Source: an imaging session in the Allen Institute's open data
# Slow waves in motor cortex, and a neuron that fires after it is paid

A mouse was offered water for making one neuron in its motor cortex fire. The neuron did bring the water, on 41 of 93 trials, but it fired most of its bursts after the water had come, when they mainly held up the next trial.

Around it, the cortex was doing something nobody had asked for. About every 1.8 seconds a wave of activity rose across the whole imaged field. Cells tended to burst as the wave crested, and the mouse tended to start licking there too. The waves faded while it drank. They even leaked into the apparatus and helped decide when trials began.

## The circuit and the task

Layer 2/3 of motor cortex is a recurrent network of excitatory cells. It combines input from the thalamus and other cortical areas and feeds the deeper cells that send commands towards the muscles. Here 39 hand-picked excitatory cells, 125 µm below the surface of primary motor cortex, were imaged in a head-fixed male mouse aged four and a half months. They carried GCaMP6s, a slow calcium indicator that brightens when a cell fires. Five minutes of rest preceded 26 minutes of task.

One cell, the conditioned neuron, controlled a water spout. After a sound cue, the spout stepped towards the mouth whenever that cell's brightness exceeded a threshold, faster for a brighter cell. Nine steps within ten seconds brought it into reach, and a lick then released water. The spout stayed until just before the next cue; once it withdrew, licking could not be detected. The next trial could not start until the cell had been quiet for half a second. The link was tight: the cell's brightness predicted the number of steps in each trial (r = 0.96), and the apparatus followed it within about 0.1 to 0.3 s.

In published work with this task, mice typically improve within tens of trials, and the conditioned neuron changes more than most of its neighbours (Daie and colleagues, 2026, preprint). How much practice this mouse had had is unknown.

Below, a "burst" is a rise within half a second at least as large as the cell's baseline brightness, probably several spikes. The "background" is the signal common to all the cells. Percentages of brightness are relative to baseline.

## 1. A slow wave lifts the whole field every 1.8 seconds

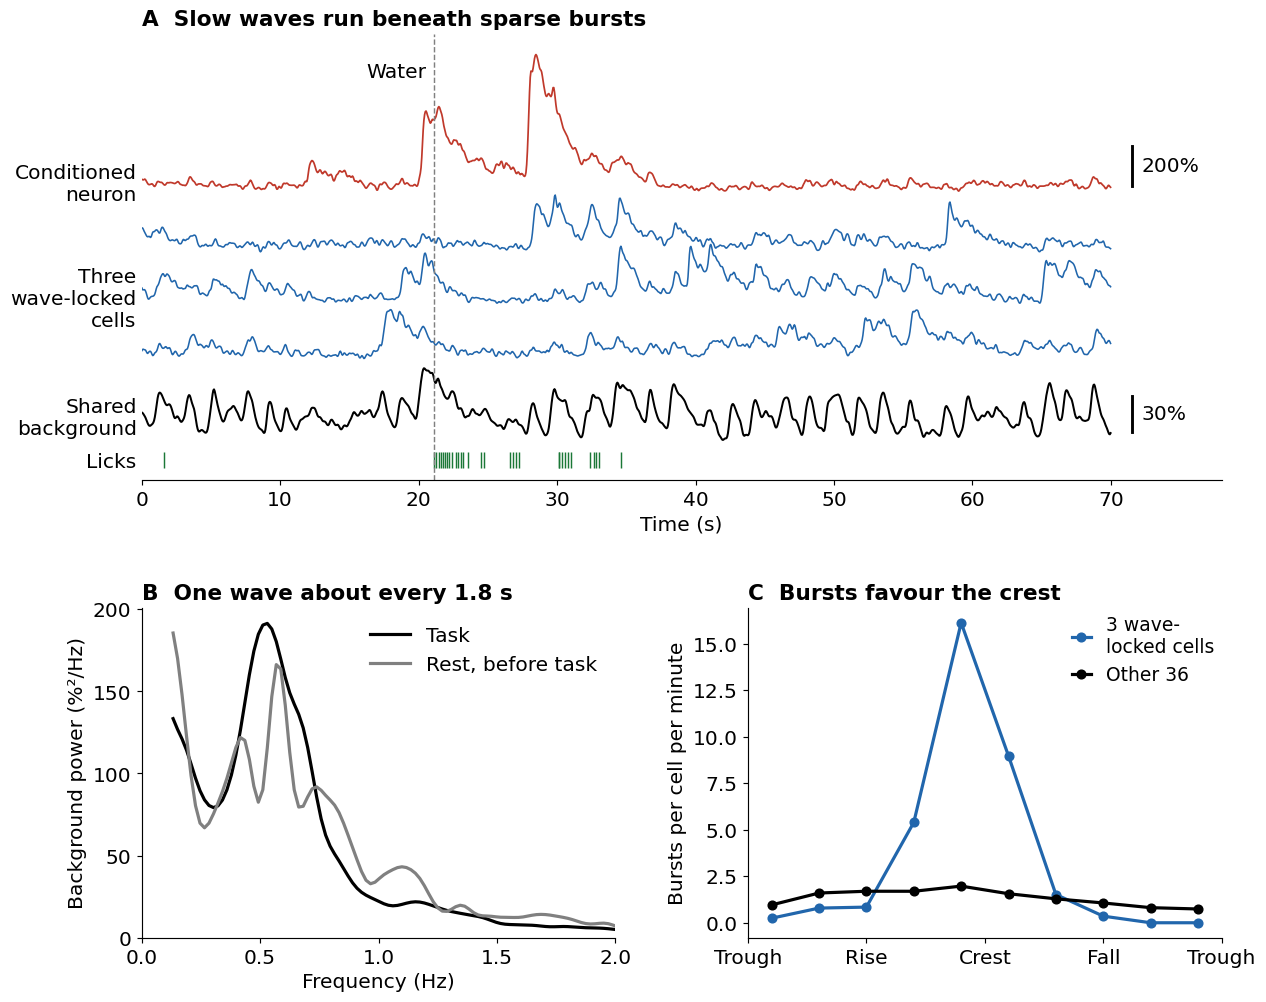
The background rose and fell 728 times during the task (panels A and B). A typical wave was 26% high and 0.7 s wide. The rhythm peaked at 0.53 Hz but kept loose time, with half the intervals between 1.5 and 2.4 s. The task did not create it, because it was already running at rest, at 0.57 Hz.

The wave appeared at all 39 cells, on average within 60 ms of the common timing. Two separate halves of the population gave nearly the same wave (r = 0.94). It bore almost no relation to measured brain movement in any direction (correlations no larger than 0.07), although movement was sampled only about once a second.

Most of this signal probably comes from neuropil, the mesh of axons and dendrites around each cell body. One sign is that waves in which no recorded cell burst were as tall as the others (25% against 26%). In anaesthetised mice, neuropil calcium closely follows the local electrical field potential (Tort-Colet and colleagues, 2023). The waves are therefore best read as surges of activity in the excitatory axons and dendrites of the whole patch.

Their origin is open. Motor cortex shows slow voltage swings in quiet wakefulness, though the reported ones are faster, at 2 to 4 Hz (Puggioni and colleagues, 2013). The waves could instead accompany repeated small movements, since face and limb movements were not measured here. A third possibility is abnormal activity. Some related mouse lines, occasionally including one with this same indicator gene, produce epilepsy-like discharges at about 0.1 to 0.5 Hz, largest in a region that includes motor cortex (Steinmetz and colleagues, 2017). Those too may appear mainly in neuropil while sparing many cell bodies, so only an electrode could settle the matter.

## 2. Only about two of the 39 cells burst in each cycle

Against this busy background, the cell bodies were sparing. The median cell burst 1.1 times a minute, with a range of 0.2 to 4.7. The ten busiest cells made 53% of the 1,479 bursts. A whole cycle typically held bursts from two cells, only one of them near the crest, and 21% of cycles held none. Smaller events go uncounted.

Bursts nevertheless followed the wave (panel C). They began about three times as often around the crest as around the trough, and 3.8 times as often at rest. This is not simply background light added to the cells. The background was subtracted first, the median burst (184%) was seven times taller than a wave, and subtracting half as much again hardly changed the ratio. The very largest bursts were less tied to the wave, with a ratio of 1.7.

Sixteen cells had a reliable preferred moment in the cycle. Fourteen favoured the rise or crest, and two favoured the approach to the trough. Three cells were almost completely locked, starting 95% of their 251 bursts in the upper half of the cycle. At rest the same three did so for 41 of 43 bursts, so the locking was a stable trait. The other 36 cells together favoured the crest only about twofold.

Yet these three were not a team. Each burst on only 11 to 13% of waves, and one bursting said almost nothing about whether another would (correlations of −0.02 to 0.06). Across all cells, the median correlation between pairs was just 0.08, background included. A plausible mechanism is that the wave brings many cells near threshold together, while each cell's own inputs decide whether it crosses. The cells share their opportunities to fire but take them separately.

## 3. Licking starts on a crest, and drinking flattens the waves

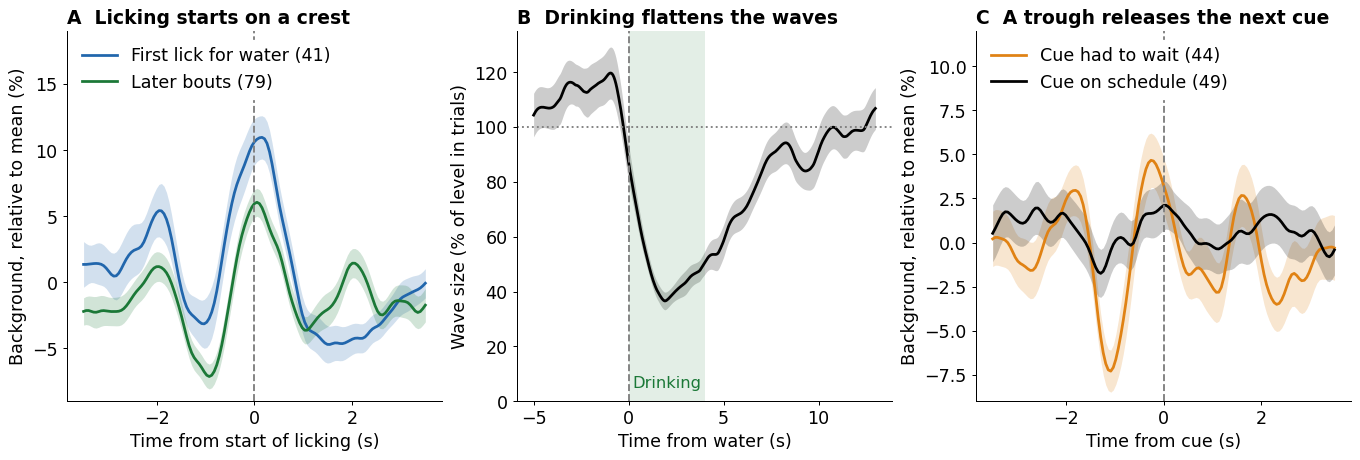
Of 120 bouts of licking, 99 began in the upper half of the cycle, which occupied 48% of the time (panel A; p < 0.001 against time-shifted licks). This held for the lick that released the water (35 of 41) and for the short bouts with which the mouse returned to the spout afterwards (64 of 79). The background began climbing a second before the tongue made contact and was halfway up 0.46 s before contact. The wave is therefore not a response to touch or taste.

Does licking join a rhythm already under way, or does preparing to lick make a wave? An earlier crest appeared two seconds before the first lick, which suggests an ongoing rhythm. Against a strict pacemaker, the background's history up to a second before a bout did not reliably forecast a crest at its start. The tongue may also have moved before it first touched the spout. The waves and the onset of licking are coupled, but which drives which is unsettled.

Sustained drinking had a different effect (panel B). The first bout lasted a median of four seconds. Between 1.5 and 4 s after water, the waves shrank to 42% of their usual size during trials, and they were smaller than usual after all 41 rewards. They regained 80% of their size by about seven seconds. The spout's arrival did not do this: on 11 trials in which the mouse left it waiting for over two seconds, the waves continued at 134%.

The circuit did not fall silent during drinking. The background settled near its average level, well above its troughs. The three wave-locked cells dropped from 3.2 to 1.1 bursts a minute, yet the overall rate of the 38 unconditioned cells barely moved (1.3 to 1.4). Only four of them changed their mean activity reliably, two up and two down.

Drinking thus changed the timing of activity much more than its amount. This resembles the known suppression of slow fluctuations in motor cortex during movement (Puggioni and colleagues, 2013). Steady drive from the thalamus, or a neuromodulator such as acetylcholine, is a reasonable guess at the cause. Water, tongue movement and arousal cannot be separated here.

## 4. The waves leak into the machine and imitate anticipation

The apparatus read all the light at the conditioned neuron, including the background, and its threshold was low. On failed trials the spout still crept a median of three of the nine steps, and 79% of such steps were triggered in the upper half of the cycle. The waves mainly set their timing: without them, the cell would still have spent four-fifths as long above threshold. Twelve of the 41 successes came without a full burst, presumably from smaller events helped by background and noise.

Troughs mattered too (panel C). Before 44 cues, the apparatus had to wait for the conditioned neuron to dim. In those cases the whole field dipped 5.6% below its mean about a second before the cue, then rose 4.5% above it just before the sound. That looks like a cortex getting ready for a trial.

The likelier cause runs the other way. A trough pulls the fading cell below threshold, the apparatus releases the cue after a fixed delay, and the next wave arrives at about the same time. When other cells faded in the same way, with no cue to follow, the field showed a similar dip (4.3%) and a smaller rebound (1.4%). Before the 49 cues that came on schedule there was no reliable dip or rise overall. The ten of those that followed a reward did show a 5% rise without a dip, so the rise is less fully explained.

The cue itself did little. It evoked no clear background response and reliably excited just one of the 38 unconditioned cells.

## 5. One cell fires at length during four lulls in the waves

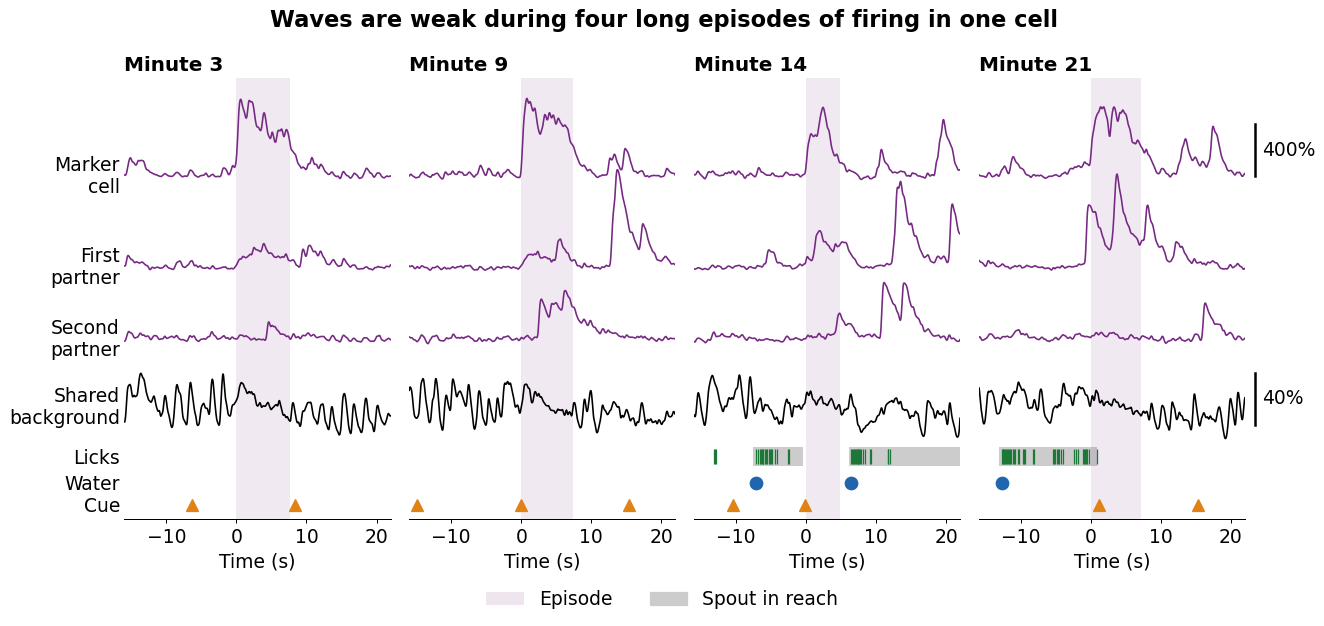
Four times, five to six minutes apart, one cell stayed intensely active for five to eight seconds, reaching more than 500% above baseline (shaded). Each time the waves were only 24 to 39% of their usual size. Away from rewards, waves that small occurred only 4% of the time. The first two episodes came long after any water. The last two began 7 and 13 s after a reward, when drinking had already halved the waves. The spout was out of reach almost throughout, so any licking went unseen.

One partner cell joined all four episodes and another joined three. Their time courses differed, so they are not one cell seen repeatedly. This marker cell and its first partner were the most correlated pair in the field (r = 0.38), but outside these episodes and their aftermath the correlation was 0.05. What looked like a standing group of cells was the product of four brief events.

The marker cell stayed quiet during drinking, when the waves were about as flat, so it does not simply signal their absence. My guess is another sustained action, such as grooming or a shift of posture, or a jolt of arousal, since two episodes began just as the cue sounded. If so, different behaviours suppress the same rhythm while engaging different cells. Four episodes, noticed after the fact, make this a lead and no more. The waves also paused at a few other times without the marker cell.

## 6. The conditioned neuron fires most after the water has come

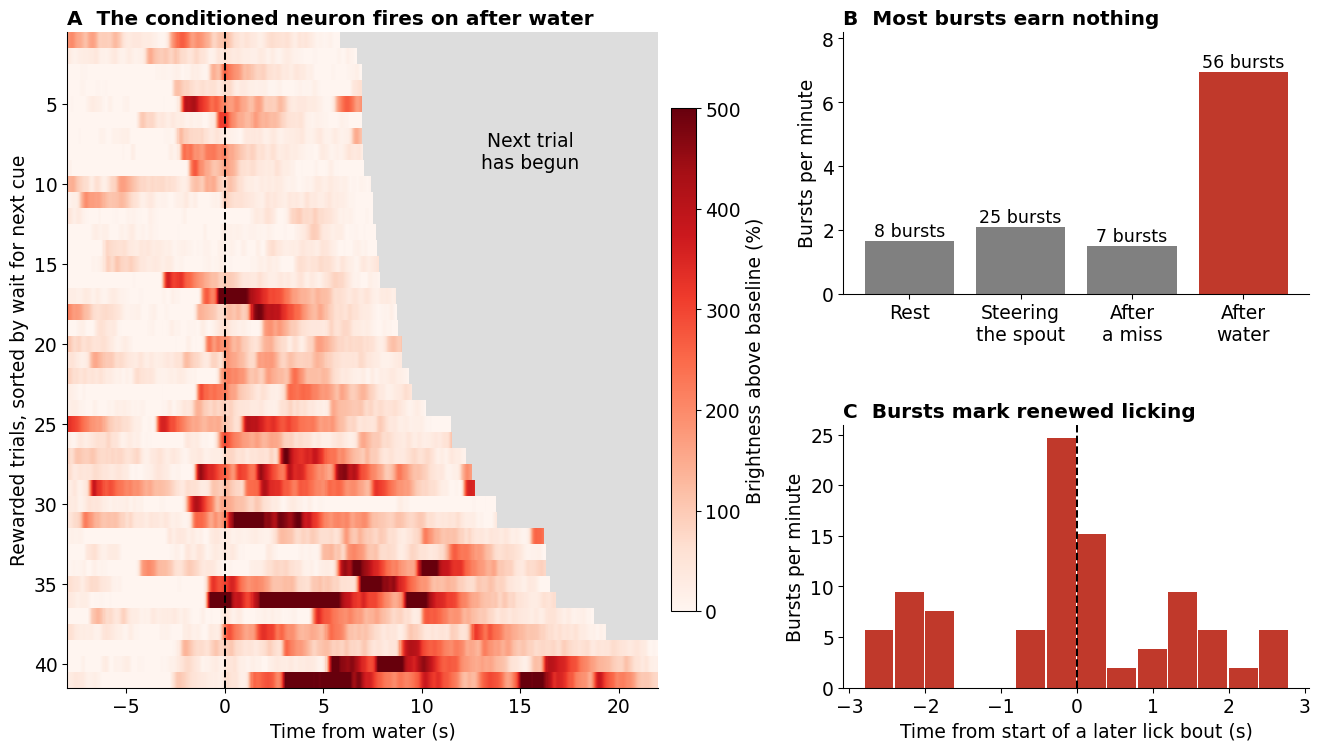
The conditioned neuron was the second busiest cell, with 93 bursts and a median height of about 240%. One burst was usually enough to win. Twenty-nine successes followed a single burst, with the spout arriving a median of 0.9 s later. Seven of these bursts began just before the cue, too late to delay it, and won on their lingering glow. Only three of the 52 failures contained a burst, two of them in the last half second.

But 56 of the 93 bursts came between the water and the next cue (panels A and B), and only five of them won the following trial. There the cell burst 6.9 times a minute. It burst 2.1 times a minute while it could steer the spout, 1.5 after a failure and 1.7 at rest. These were fresh bursts, not the afterglow of the winning one. Nor does the excess arise because bursts prolong the interval: in a fixed 5.5 s after water, the rate was 6.7 a minute.

The cell might simply fire in clusters, with the first burst earning the water and the rest following regardless. It did produce one cluster at rest. However, after the 13 rewards with no burst in the preceding five seconds, it still burst 5.9 times a minute (seven bursts, p = 0.015). And outside the period after water, a burst that was soon followed by water led to another within eight seconds in 15 of 25 cases. Without water, only 1 of 11 did.

Over a third of the late bursts were tied to the mouth (panel C). Twenty-one of the 56 began within 0.4 s of the mouse resuming licking. Chance predicts seven, or nine if both merely followed the wave. The cell also burst with no contact at the spout.

The habit was costly. Waiting for the cell to dim added 175 s to the session after successes, against 24 s after failures, and once held the task up for 34 s. Daie and colleagues also found that activity after reward lengthens the gap between trials. In this cell it comes largely from new bursts, many linked to renewed licking.

The simplest explanation is that the cell already received input related to the mouth or to checking for more water. A more speculative one is that reward briefly favours whatever activity came just before it. The session cannot choose between them, because it recorded no drinking before the cell was put in control.

## 7. The mouse improved more clearly at collecting water than at earning it

Successes numbered 10, 17 and 14 in successive blocks of 31 trials, with no reliable trend (p = 0.17). Successful trials did not become reliably faster.

Some evidence does favour learning. The conditioned neuron's rate while steering rose from 0.9 bursts a minute in the first block to 3.0 and 2.6, although this rests on only 25 bursts. Its total count doubled from the first to the last third of the session, while the other cells gained 18%. Its resting activity would have won only about 20 to 24% of trials, against the 44% achieved.

Each point has a weakness. The resting estimate comes from eight bursts. The total includes bursts that follow water, so more rewards inflate it. The thresholds were changed six times in the first 29 trials. The first block also held most of a 166 s spell without a single burst, during which the other cells fired normally.

The previous trial had no clear hold on the next. Success followed success 54% of the time and followed failure 37% of the time, a difference within chance (p = 0.14). The size of the waves before the cue did not predict the outcome either.

What did change was collection. On 8 of the first 14 successes the mouse left the spout waiting for more than two seconds, once for 11 s. On the last 12 it always licked within a second (trend, p = 0.002). It may have been learning that the spout's arrival meant water, or simply growing more attentive. Either way, many early rewards came seconds after the activity that earned them, probably a poor signal for strengthening the right synapses.

## What this session shows

In this one mouse, the odds that a layer 2/3 cell would burst rose and fell with a slow shared rhythm, and sustained drinking damped that rhythm. The conditioned neuron was engaged more by the aftermath of reward than by the chance to earn it. The 39 cells were chosen by hand, so their rates probably overstate those of the layer as a whole. The protocol also scheduled a blue-light period after every trial, won or lost. It left no visible mark on the fluorescence, and whether any light was delivered is unknown.

Whether the rhythm is ordinary quiet wakefulness, a trace of unseen movement or a peculiarity of this mouse remains open. Whichever it is, an interface meant to listen to one neuron was also listening to the state of the cortex around it.

